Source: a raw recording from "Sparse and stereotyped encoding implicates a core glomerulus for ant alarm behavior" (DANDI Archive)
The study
The authors image odour-evoked calcium responses in the antennal lobe, the brain's first smell centre, of living clonal raider ants (Ooceraea biroi). They give alarm pheromones, general odorants or paraffin oil (control), to ask how alarm pheromones are represented across glomeruli and how alike this is between individuals.

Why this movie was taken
It is one trial of the unilateral alarm pheromone set, with 48% 4-methyl-3-heptanone given from 2.3 to 7.3 s. The worker is 97-104 days into adulthood and expresses GCaMP6s in olfactory sensory neurons (ObirOrco-QF2, 15xQUAS-GCaMP6s); their axons end in glomeruli, which brighten as calcium rises. Right antennal lobe; up is lateral, right is anterior (the picture may be rotated or mirrored). Left panel: fluorescence, dim planes brightened. Right panel: rise over the first two volumes, black 0% or less to white +150%; falls are not shown. Two-photon maximum projection of 8 of 33 planes (35-140 µm deep, 15 µm apart), so depths are merged and some are missed. 40 volumes, about 1.2 s apart, 0 to 47.18 s; 0.385 µm per pixel. Sideways shifts were corrected; movement or depth drift can still cause speckle, patches or bright edges.

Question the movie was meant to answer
Does fluorescence in the antennal lobe change around the odour pulse and, if so, where, when and for how long?

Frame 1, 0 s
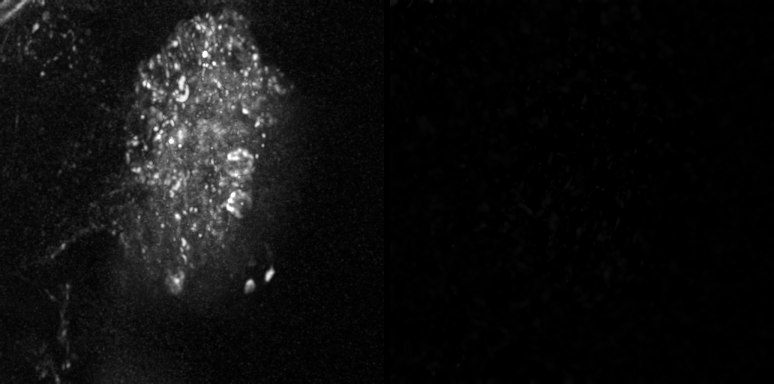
The antennal lobe is at rest here, about two seconds before the odour arrives. In ants, odorant receptors working with the co-receptor Orco depolarise sensory neurons in the antenna. Their spikes travel down axons that sort, largely by receptor type, into glomeruli, about 500 of them in this species. Calcium entering the axon terminals triggers transmitter release onto projection neurons and local interneurons. Only the sensory neurons carry GCaMP6s, so this movie reports the lobe's input, not the output after local processing.

The sensory axons fill the elongated lobe with a granular neuropil. A few glomeruli stand out as bright rims, two of them along the anterior side, probably because terminals are dense near their edges. This resting brightness mixes GCaMP expression, baseline calcium and the merging of depths, so it does not mark odour-responsive glomeruli. Fine processes posterior and medial to the lobe may be other labelled fibres. The near-black change map fits a quiet lobe, but this volume is part of its own baseline, so it must lie close to zero.

4-Methyl-3-heptanone, an alarm pheromone of this ant, will test whether its input enters through a few dedicated glomeruli or a broad set, and how long the calcium rise lasts.

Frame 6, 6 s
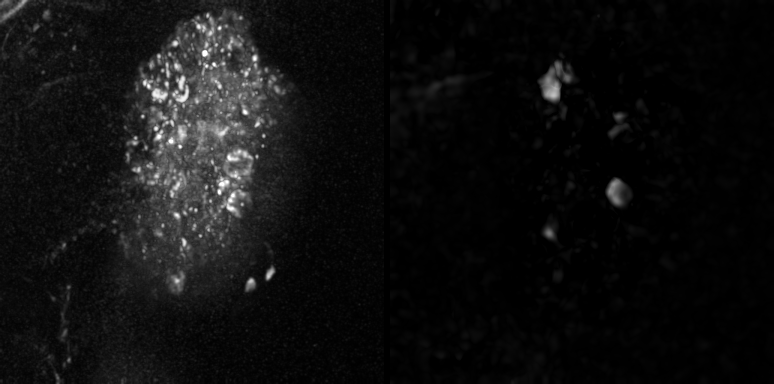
A few glomeruli now receive strong input while most of the sampled lobe stays quiet. Sensory neurons tuned to 4-methyl-3-heptanone are probably firing, opening calcium channels in their terminals. Calcium stays near baseline through about 3.6 s, then at 4.8 s jumps in a posterolateral glomerulus and rises weakly in a medial one. An anterior glomerulus shows only a crescent then, but fills by 6 s, between or overlapping the two rimmed ones. Fainter patches lie lateral to it.

The lag after the valve opens probably combines odour travel with slow GCaMP6s reporting. The stagger could reflect receptor sensitivity, but also planes being scanned at different moments. Compact, growing patches at separate sites argue for glomerular input rather than movement. This favours a few dedicated entry points, though skipped planes could hide others.

The streak posterior to the lobe is less certain: a posteromedial fibre dims meanwhile, suggesting slight depth drift.

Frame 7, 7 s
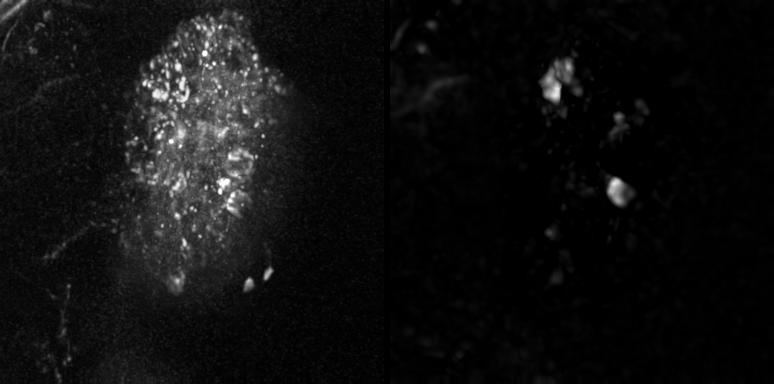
The same few glomeruli keep receiving input as the pulse nears its end, with little spread to new sites. The posterolateral and anterior glomeruli brighten further. Sustained firing probably brings calcium into the terminals faster than it is cleared, though slow GCaMP6s would also stretch the rise. Next to the posterolateral glomerulus, a lateral-anterior lobule fills in, either a neighbouring glomerulus with weaker input or a separately branching part of the same one. The faint patches lateral to the anterior glomerulus extend slightly.

The medial glomerulus instead dims while odour is still being delivered. Adaptation of its sensory neurons or presynaptic inhibition could do this, but so could a small depth shift. Drift is a real concern: fibres and spots outside the lobe, on its posterior side, show larger apparent rises, and a posteromedial fibre has reappeared. The two strong glomeruli stay fixed in place and keep their compact shape, so drift explains them poorly.

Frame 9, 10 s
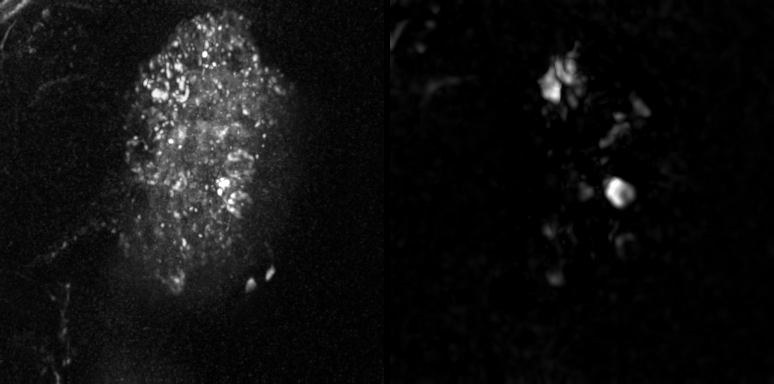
Input to the main glomeruli outlasts the odour command, which ended at 7.3 s. The anterior glomerulus keeps brightening through 8.5 and 9.7 s, nearing the top of the scale, while the posterolateral one roughly holds its level. A slowly decaying GCaMP6s signal could maintain brightness but would hardly raise it, so calcium is probably still entering these terminals. The first rise trailed the valve by more than a second, so a similar delay in odour clearance, or receptors staying active, could keep the neurons firing.

Weaker sites join without the whole lobe lighting up. The patches lateral to the anterior glomerulus extend, a small patch appears posterior to it and a faint crescent medial to it. These may be less sensitive inputs, though the crescent could be an edge effect. The medial glomerulus regains only a little of what it lost at 7 s and stays well below its 6 s level, so adaptation or presynaptic inhibition there remains possible, as does a depth shift. A separate patch about 17 µm farther medial, barely visible at 7 s, strengthens instead. Meanwhile, the spots and streak outside the lobe fade by 10 s, so drift does not explain the continuing rise of the main glomeruli.

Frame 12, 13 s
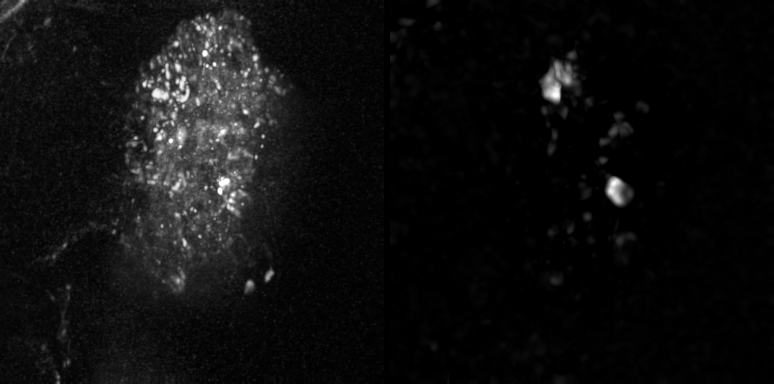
The two main glomeruli still hold high calcium almost 6 s after the odour command ended, but the anterior one has stopped rising. It peaks near 11 s, when its brightest part exceeds the +150% ceiling of the map, and by 13 s has lost about 30% of its mean rise, mostly in the last volume and most strongly on its anterior side. The posterolateral core is unchanged and its neighbouring lobule dims slightly. Residual odour or lingering receptor activity could sustain firing, but with no further rise, slow calcium clearance and GCaMP6s decay could now account for much of the persistence.

The patches lateral to the anterior glomerulus are full at 11 s, then shrink and break up, and both medial patches fade. Less sensitive neurons would probably fall silent first as odour thins. However, the strong anterior glomerulus drops together with these weak sites while the streak outside the lobe disappears and the rimmed anterior glomeruli dim in raw fluorescence. A loss this sudden and shared is more likely a depth shift affecting the anterior side than a waning of input. New specks medial to the posterolateral glomerulus may have the same cause, so they are not clear recruitment.

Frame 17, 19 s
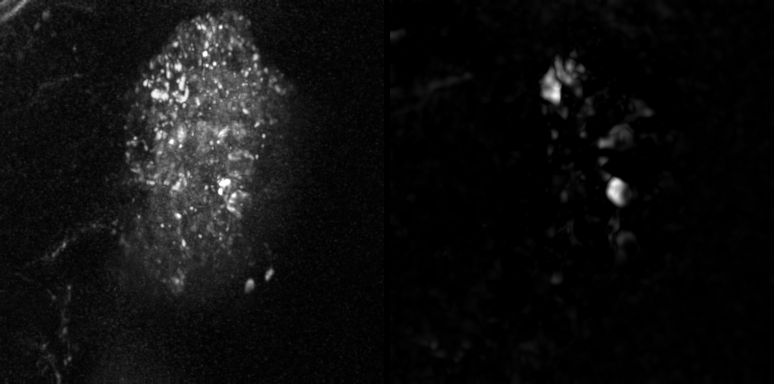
The two main glomeruli still hold raised calcium nearly 12 s after the odour command ended, but they begin to part. The anterior glomerulus rebounds at 14-15 s to within about a tenth of its peak, then falls to roughly two-thirds of it by 18-19 s. The posterolateral core keeps its level, while its neighbouring lobule dims a little and breaks into separate patches. In other neurons GCaMP6s signals usually decay within a few seconds, so slow reporter decay, which I gave much of the credit at 13 s, now looks insufficient for the posterolateral site. Sensory neurons there probably keep firing, driven by odour lingering in the air or on the antenna, or by receptors that shut off slowly; slow calcium clearance in the terminals could add to this. In flies, calcium in sensory axons can also outlast odour pulses with steep offsets (PMC5960692), so residual odour is not the only candidate.

The patches lateral to the anterior glomerulus refill by 15-16 s and largely persist, except that the most lateral one fades by 19 s. Rebounding together, they and the anterior glomerulus show that the loss at 13 s was mostly not a loss of input. The streak outside the lobe, on its posterior side, returns with them, as a depth shift would predict, though real fluctuation in weak input remains possible. The medial glomerulus stays faint.

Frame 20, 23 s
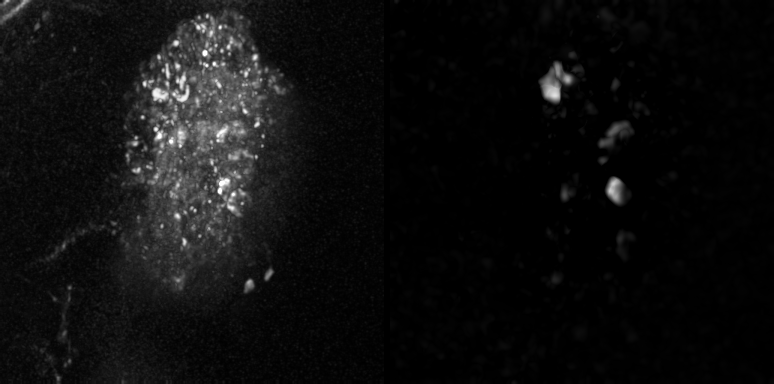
Input to the lobe is slowly subsiding, yet the two main glomeruli still hold raised calcium almost 16 s after the odour command ended. The anterior glomerulus keeps falling, most clearly on its anterior side, to about half its peak by 22-23 s, whereas the posterolateral core dims only slightly. Its neighbouring lobule loses more, shrinking to a small bright spot. If the lobule receives weaker input, its neurons would probably drop out first as residual odour thins. The gradual fall fits sensory firing that tapers off rather than stops, though slow calcium clearance could contribute.

The nearest patch lateral to the anterior glomerulus holds at 21 s, then weakens, even though the streak outside the lobe has already gone by 21 s. This weakens my suggestion at 19 s that one depth shift explained both, and makes weak, lasting input there more likely. A small patch posterior to the anterior glomerulus, first faint at 19 s, strengthens. It lies about 9 µm farther posterior than the one that joined at 8-10 s and then faded, so it is a new site rather than a persisting one, and its late onset suggests drift. Many surrounding specks vanish, as expected of motion artefacts.

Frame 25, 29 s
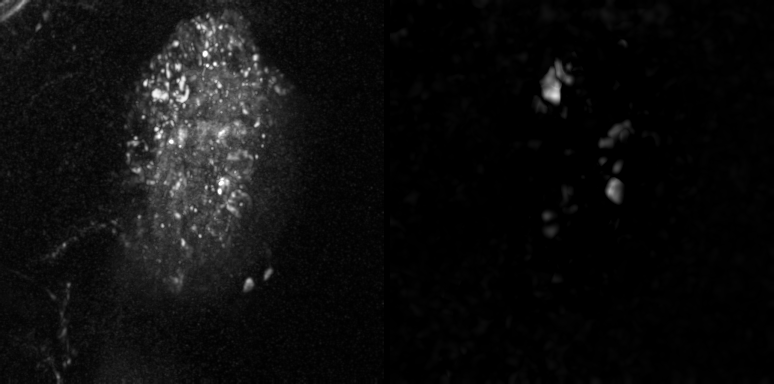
The two main glomeruli still hold raised calcium nearly 22 s after the odour command ended, and they continue to decline at different rates. The anterior glomerulus dims and narrows, again from its anterior side, while the posterolateral core stays almost unchanged and is now the brighter of the two; its lobule fades further. The posterolateral glomerulus was also the first to rise clearly, so its neurons may be more sensitive and keep responding to thinner residual odour. Slower receptor shut-off or calcium clearance there could do the same, and a depth shift could be trimming the anterior glomerulus.

The faint crescent medial to it disappears by 27 s and the farthest medial patch almost by 29 s, whereas the nearest lateral patch persists weakly. Two small spots appear abruptly posteromedial to the anterior glomerulus at 27 s, and another on its lateral side at 28 s. One of the pair sits where the medial glomerulus responded at 5-6 s, so that glomerulus could be active again; the other lies about 6 µm lateral to it, where no earlier response was seen. Late onsets in the same volume are probably depth drift, since a posteromedial fibre also reappears, though spontaneous firing is possible.

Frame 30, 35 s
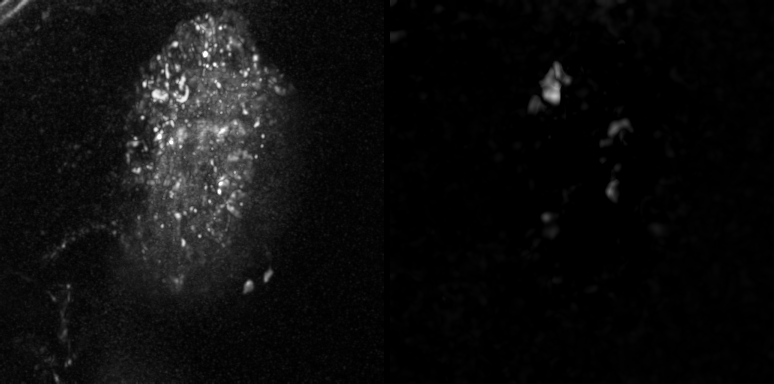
Input to the anterior glomerulus keeps winding down, while the posterolateral glomerulus holds raised calcium nearly 28 s after the odour command ended. The anterior glomerulus dims and shrinks to a narrow strip, although the rimmed glomeruli around it hold steady in raw fluorescence, so a depth shift across that whole region is a poor explanation for this stretch of its decline. The posterolateral core and the remains of its lobule barely change. Their divergence still fits sensory neurons that keep responding to thinner residual odour, or slower receptor shut-off or calcium clearance, at the posterolateral site. The nearest patch lateral to the anterior glomerulus also persists, so weak starting input does not always end first; smaller spots around it fade.

A patch posteromedial to the posterolateral core, faint at 29 s, jumps within one volume to a rise of about 60% where brightest at 30 s, then loses nearly half of it by 35 s. So late and abrupt a rise is hard to link to the pulse. Its jump and decay suit a spontaneous burst of firing better than a lasting depth shift, though drift beside bright terminals cannot be excluded. The two spots that appeared at 27 s also persist, so any drift behind them is a sustained offset rather than a brief jolt.

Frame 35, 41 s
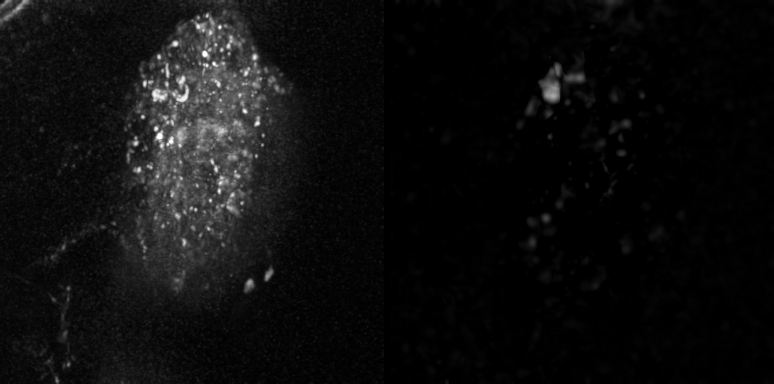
Input to the anterior glomerulus has nearly returned to baseline, while the posterolateral glomerulus still holds raised calcium almost 34 s after the odour command ended. The anterior response shrinks steadily from a compact wedge to faint, thin fragments by 41 s, whereas the posterolateral core loses only a little brightness and keeps its shape. Their divergence still fits posterolateral neurons that fire to thinner residual odour, or slower receptor shut-off or calcium clearance there. A rise this stable could, however, also include a lasting depth offset.

The nearest patch lateral to the anterior glomerulus weakens through 39 s, rebounds at 40 s, then breaks up, so its remaining signal is no longer a reliable measure of weak input. A bar-shaped patch also appears abruptly beside the posterolateral core, on its anterior side, at 40 s, as small specks spread across the lobe. Scattered, late onsets like these are probably depth drift rather than recruitment, especially as posterior fibres change in the raw fluorescence, though spontaneous firing remains possible.

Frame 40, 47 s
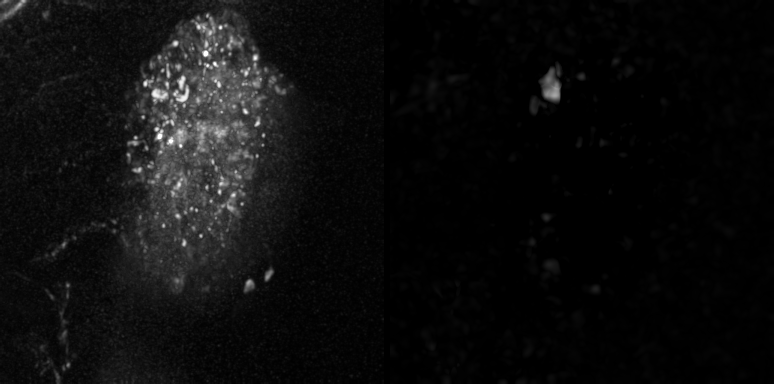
The recording ends with raised calcium essentially confined to the posterolateral glomerulus, almost 40 s after the odour command ended. Its core barely changes from 41 to 47 s, while the last anterior fragments and the scattered spots in the medial lobe fade. Terminals there are probably still driven by residual odour or slowly closing receptors, or clear calcium slowly; with no return to baseline, the full duration is unknown.

The bar beside the core, present since 40 s, vanishes abruptly by 47 s along with many specks, as faint streaks appear outside the lobe on its posterior side. This supports a depth shift rather than recruitment. The core keeps its shape and brightness through that shift, so the lasting depth offset I raised at 41 s is less likely to explain its signal. The patch posteromedial to it also survives, but its late onset leaves its cause open.

Overall, this trial favours input through a few glomeruli with very different decay times, within the sampled planes.

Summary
Odorant receptors with Orco excite antennal sensory neurons, whose axons sort into glomeruli, largely by receptor type. GCaMP6s in these axons reports calcium entering the lobe's input terminals, not its output. The lobe stayed near baseline through 3.6 s. At 4.8 s, during the 2.3-7.3 s pulse of 4-methyl-3-heptanone, calcium jumped in a posterolateral glomerulus, and an anterior one filled by 6 s. Weaker signals appeared medially and lateral to the anterior glomerulus, while most of the sampled lobe stayed quiet. The anterior glomerulus kept brightening after the odour command ended, peaked near 11 s, dipped and rebounded at 13-15 s, then fell to about two-thirds by 18-19 s, half by 22-23 s and fragments by 41 s. The posterolateral core was still raised at 47 s, though its neighbouring lobule had faded. Sensory neurons probably kept firing to residual odour or through slowly closing receptors; slow calcium clearance could add to this. Depth drift probably explains the 13 s dip and many late specks, and may exaggerate the anterior decline.

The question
Yes: fluorescence rises around the pulse, in a few compact glomeruli rather than across the lobe, in line with the sparse alarm pheromone responses reported for this species (PMC11265976). The 0 and 10 s frames show this clearly for the posterolateral and anterior glomeruli, with onset between 3.6 and 6 s. Duration is answered only partly: the anterior rise lasts about 35 s (19, 35 and 47 s frames), while the posterolateral rise outlasts the recording. In this ant's 3% trial a similarly placed pair responds, the posterolateral one again first, although movement adds widespread late patches. In a paraffin oil trial from another ant, speckle flashes across the lobe at 2.4-3.6 s, but no compact site comes on with the pulse and stays. Together these favour an odour response over an effect of the valve, though this ant's own oil trial was not seen. Weak medial and lateral sites are less certain, because drift produces similar patches. Skipped planes could hide other responding glomeruli, and falls are not mapped.

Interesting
1. The posterolateral core outlasts the anterior glomerulus, which had the higher mean peak. Its neurons may be more sensitive, or their receptors or calcium may recover more slowly. At 36 s the posterolateral core keeps about 75% of its peak here but only about 40% in the same ant's 3% trial, as lingering odour would predict. I am moderately confident of the difference, less so of its cause. A dilution series with measured odour clearance, and single-plane imaging, would separate these.

2. The lobule beside the posterolateral core fills later and fades before it. It could be a neighbouring glomerulus with less sensitive input, or part of the same glomerulus. I am unsure which; anatomical reconstruction and full-stack responses at several doses would tell.

3. The two rimmed anterior glomeruli lose about 35% of their resting raw fluorescence, mostly by 29 s, while most of the lobe loses about 10%. The same ant's 3% trial repeats this, and a similarly bright lateral glomerulus barely fades, so brightness-dependent bleaching explains it poorly. Odours can suppress firing of sensory neurons in flies (PMC5676773), and presynaptic inhibition could also lower calcium, but a depth drift that recurs in each trial would look the same, so my confidence in a biological fall is low to moderate. A calcium-insensitive second label, paraffin oil trials in this ant and blocking GABA receptors would test this.

